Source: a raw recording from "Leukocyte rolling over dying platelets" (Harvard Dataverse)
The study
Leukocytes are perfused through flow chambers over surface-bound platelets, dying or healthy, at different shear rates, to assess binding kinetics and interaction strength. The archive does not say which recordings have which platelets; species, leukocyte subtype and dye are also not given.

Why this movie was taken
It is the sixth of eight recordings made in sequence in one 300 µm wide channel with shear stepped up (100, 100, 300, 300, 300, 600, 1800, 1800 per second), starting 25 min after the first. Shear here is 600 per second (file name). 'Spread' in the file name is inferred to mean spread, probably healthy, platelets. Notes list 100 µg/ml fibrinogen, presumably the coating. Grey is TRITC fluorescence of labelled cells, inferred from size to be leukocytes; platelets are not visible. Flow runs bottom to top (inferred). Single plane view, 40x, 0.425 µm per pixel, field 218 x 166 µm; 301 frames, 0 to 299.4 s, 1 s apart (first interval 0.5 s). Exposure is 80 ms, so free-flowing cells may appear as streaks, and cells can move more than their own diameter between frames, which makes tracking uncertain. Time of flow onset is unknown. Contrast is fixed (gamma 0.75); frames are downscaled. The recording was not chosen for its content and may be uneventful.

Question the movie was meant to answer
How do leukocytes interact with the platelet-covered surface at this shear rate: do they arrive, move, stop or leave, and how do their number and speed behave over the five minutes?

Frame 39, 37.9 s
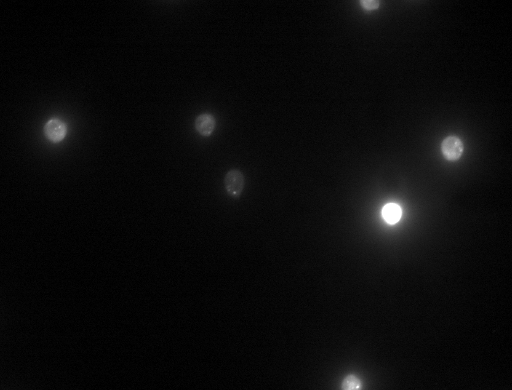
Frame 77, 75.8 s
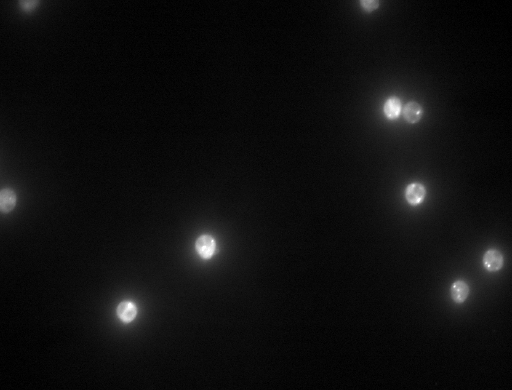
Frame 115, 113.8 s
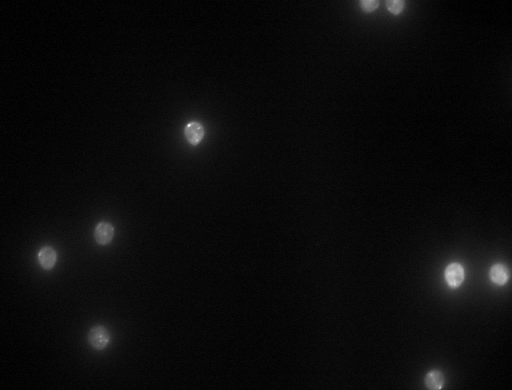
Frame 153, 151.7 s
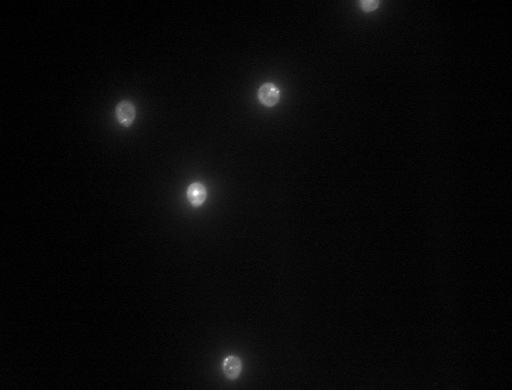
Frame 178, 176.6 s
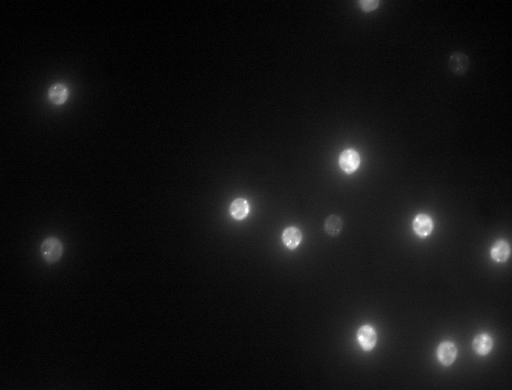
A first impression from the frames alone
Each leukocyte keeps its own rolling pace for its whole path. The earlier tracking found that speed in the first half of a path predicts speed in the second half (rank correlation about 0.8 over some 90 cells), and the frames repeatedly show fast cells overtaking slow ones a few micrometres to the side. Purely random rupture of a few identical bonds would average out more quickly. Inference: there is lasting heterogeneity, either in the cell (receptor number, microvilli, activation, subtype) or in the strip of platelets it follows. Because neighbouring lanes differ and cells follow almost straight tracks, the two causes remain confounded.

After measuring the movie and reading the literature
White blood cells keep their own rolling pace
Of 92 white blood cells rolling over a platelet-covered surface, 82 stayed on the same side (fast or slow) of the group in both halves of their path, and a cell's own earlier speed foretold its later speed better than other cells crossing the same ground did, although the surface also mattered.

First, what did not come out cleanly. The direct contest between cell and surface was not decisive in raw form: a cell's own earlier speed was closer to its later speed than the average of other cells crossing the same ground in only 40 of 68 cells at 600 per second, and 238 of 520 at 1800. Surface sharing was not seen in the two sparse 300 per second recordings. A test of the same cell on another surface, or with receptor or subtype labels, cannot be run on these files.

The observation itself is firm. Of 92 cells, 82 stay on the same side of the median in both halves of their path (rho 0.84). Identical artificial cells made from the real steps and passed through the same tracker reach at most 0.30, and the linker hardly matters. It repeats in all three other recordings, weakly in the smallest.

Is it the cell or the ground? Both. Averaged lane-mates are less noisy, so I calibrated the two predictors: own speed then wins in 45 of 68 cells (p=0.010) and explains 64% of the variation against 19%; against single lane-mates it wins in 38, loses in 20 and ties in 4 of 62. Together, own speed carries a weight of 0.73 and lane-mates 0.19. Over 42-84 um a cell keeps a correlation of 0.57 while other cells on its lane share 0.09; simulated lanes would share 0.65. Removing the surface maps leaves persistence at 0.83. At 1800 per second the cell leads only slightly (0.50 against 0.34; 284 of 520).

The surface part is real at 600 and 1800 per second. An immobile cell shows the field is unchanged, and a speed map from 1800 predicts speeds within a single 600 per second path in 60 of 66 cells, while no shifted map of 42 does as well overall. At 300 the map fails this shift test.

Imaging could bias this. Frames are 1 s apart with 80 ms exposure, so fast or free-flowing cells are under-counted and adjacent 21 um bands share frames, inflating short-range values; I therefore rely on 42 um and more. A single plane cannot show contact or height. Neither gamma nor downscaling moves centroids enough to matter (inference).

The cell property is unknown: width and brightness do not explain it, and slow cells are more stretched (rho -0.45) without that predicting later speed. A state drifting over a minute would look like a fixed trait. Nearest opened paper: PMC5349612, built-in variation around single cells. The record reports none of this. One channel, one session, unknown cell type, platelets unseen.

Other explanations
1. The strip of surface is the main cause. For: same-spot sharing 0.27 (600/s) and 0.32 (1800/s); a cell's mean speed follows the 1800/s lane mean (rho about 0.45); raw head-to-head not significant at 600/s and slightly against the cell at 1800/s. Against: calibrated tests, loss of sharing along the lane, persistence after map removal. ~10% as main cause at 600/s; ~95% as a contributor there.

2. Slowly changing cell state (activation, tethers) rather than a fixed trait. For: each cell is seen over 166 um only, and same-cell correlation falls with distance in all: 0.65 to 0.53 (600/s, by 105 um), 0.53 to 0.30 (1800/s), 0.78 to 0.41 (300/s, by 126 um). Not excluded, ~40% within the cell account.

3. Wall profile or time trend. Speed falls with distance from field centre (rho -0.23) and with time (-0.23), R2 0.20; partial half-half still 0.80. ~3%.

4. Linking or sampling artefact. Linker variants and synthetic cells argue against. ~2%.

5. Crowding. Isolated cells are faster at 1800/s (0.23), not at 600/s (-0.08), and persist as strongly. ~3%.

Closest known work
Nearest opened: PMC5349612 (passages), Li, Ha and Chemla 2017. HL-60 cells on uniform P-selectin: variation in rolling speed has a large systematic part from patchy adhesion round each cell, not bond rupture alone; PSGL-1 beads roll uniformly. Same: cell-borne, non-random speed variation. Differs: variation within one cell per turn, not lasting differences between cells; no platelets. Left as new: the cell-versus-surface split along one path on platelets, and the surface map shared between two recordings.

PMC1839892 (passages): states that individual cells under identical conditions behave differently; no split-path or lane test in passages read.

PMC9719218 (passages): culture conditions shift neutrophil rolling speed on a controlled substrate; population-level in passages read. It cites Yasunaga 2021 (Biophys J) on rolling velocity distributions, which I could not find or read; it may hold the same result.

PMC5663538 (passages): 'persistence' is sustained adhesion by subtype, a different quantity.

PMC3110418 (passages): rolling speeds of HL60 on patterned P-selectin; no per-cell persistence in passages read.

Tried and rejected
Went against my reading, kept: raw head-to-head 40 of 68 at 600/s and 238 of 520 at 1800/s; calibrated 1800/s only 284 of 520 (p=0.04). Same-lane cells are more alike (median 1.40-fold, 79 pairs) than distant ones (1.58), so lane does matter; same-cell halves 1.21. Same-spot sharing absent at 300/s: -0.02 (112 pairs, 28 cells) and -0.55 (18 pairs, 14 cells). Spread5 lane means: rho 0.52 at 1.5 um (n=25) but 0.03 at 6 um (n=60). Main lane sharing does not fall smoothly (3-6 um: 0.20 at the same spot, 0.19 at 21 um; <3 um: 0.27, 0.10, 0.06, 0.07, 0.13, 0.13).

Method changes: first tracker fragmented paths; whole-path lane pairing was weak (0.07 after trend) because tracks tilt about 6%. Blob area correlated with speed (-0.37), but half-maximum width does not (-0.14, p=0.23); brightness 0.04. Elongation goes with slow rolling (-0.45; 1800/s -0.19) but not with later speed beyond earlier speed (-0.04; -0.05). Time-lag correlation is biased because slow cells fill long lags.

Dropped from the first version: the claim that patches scale speed equally at both shears, which rested on one regression slope.

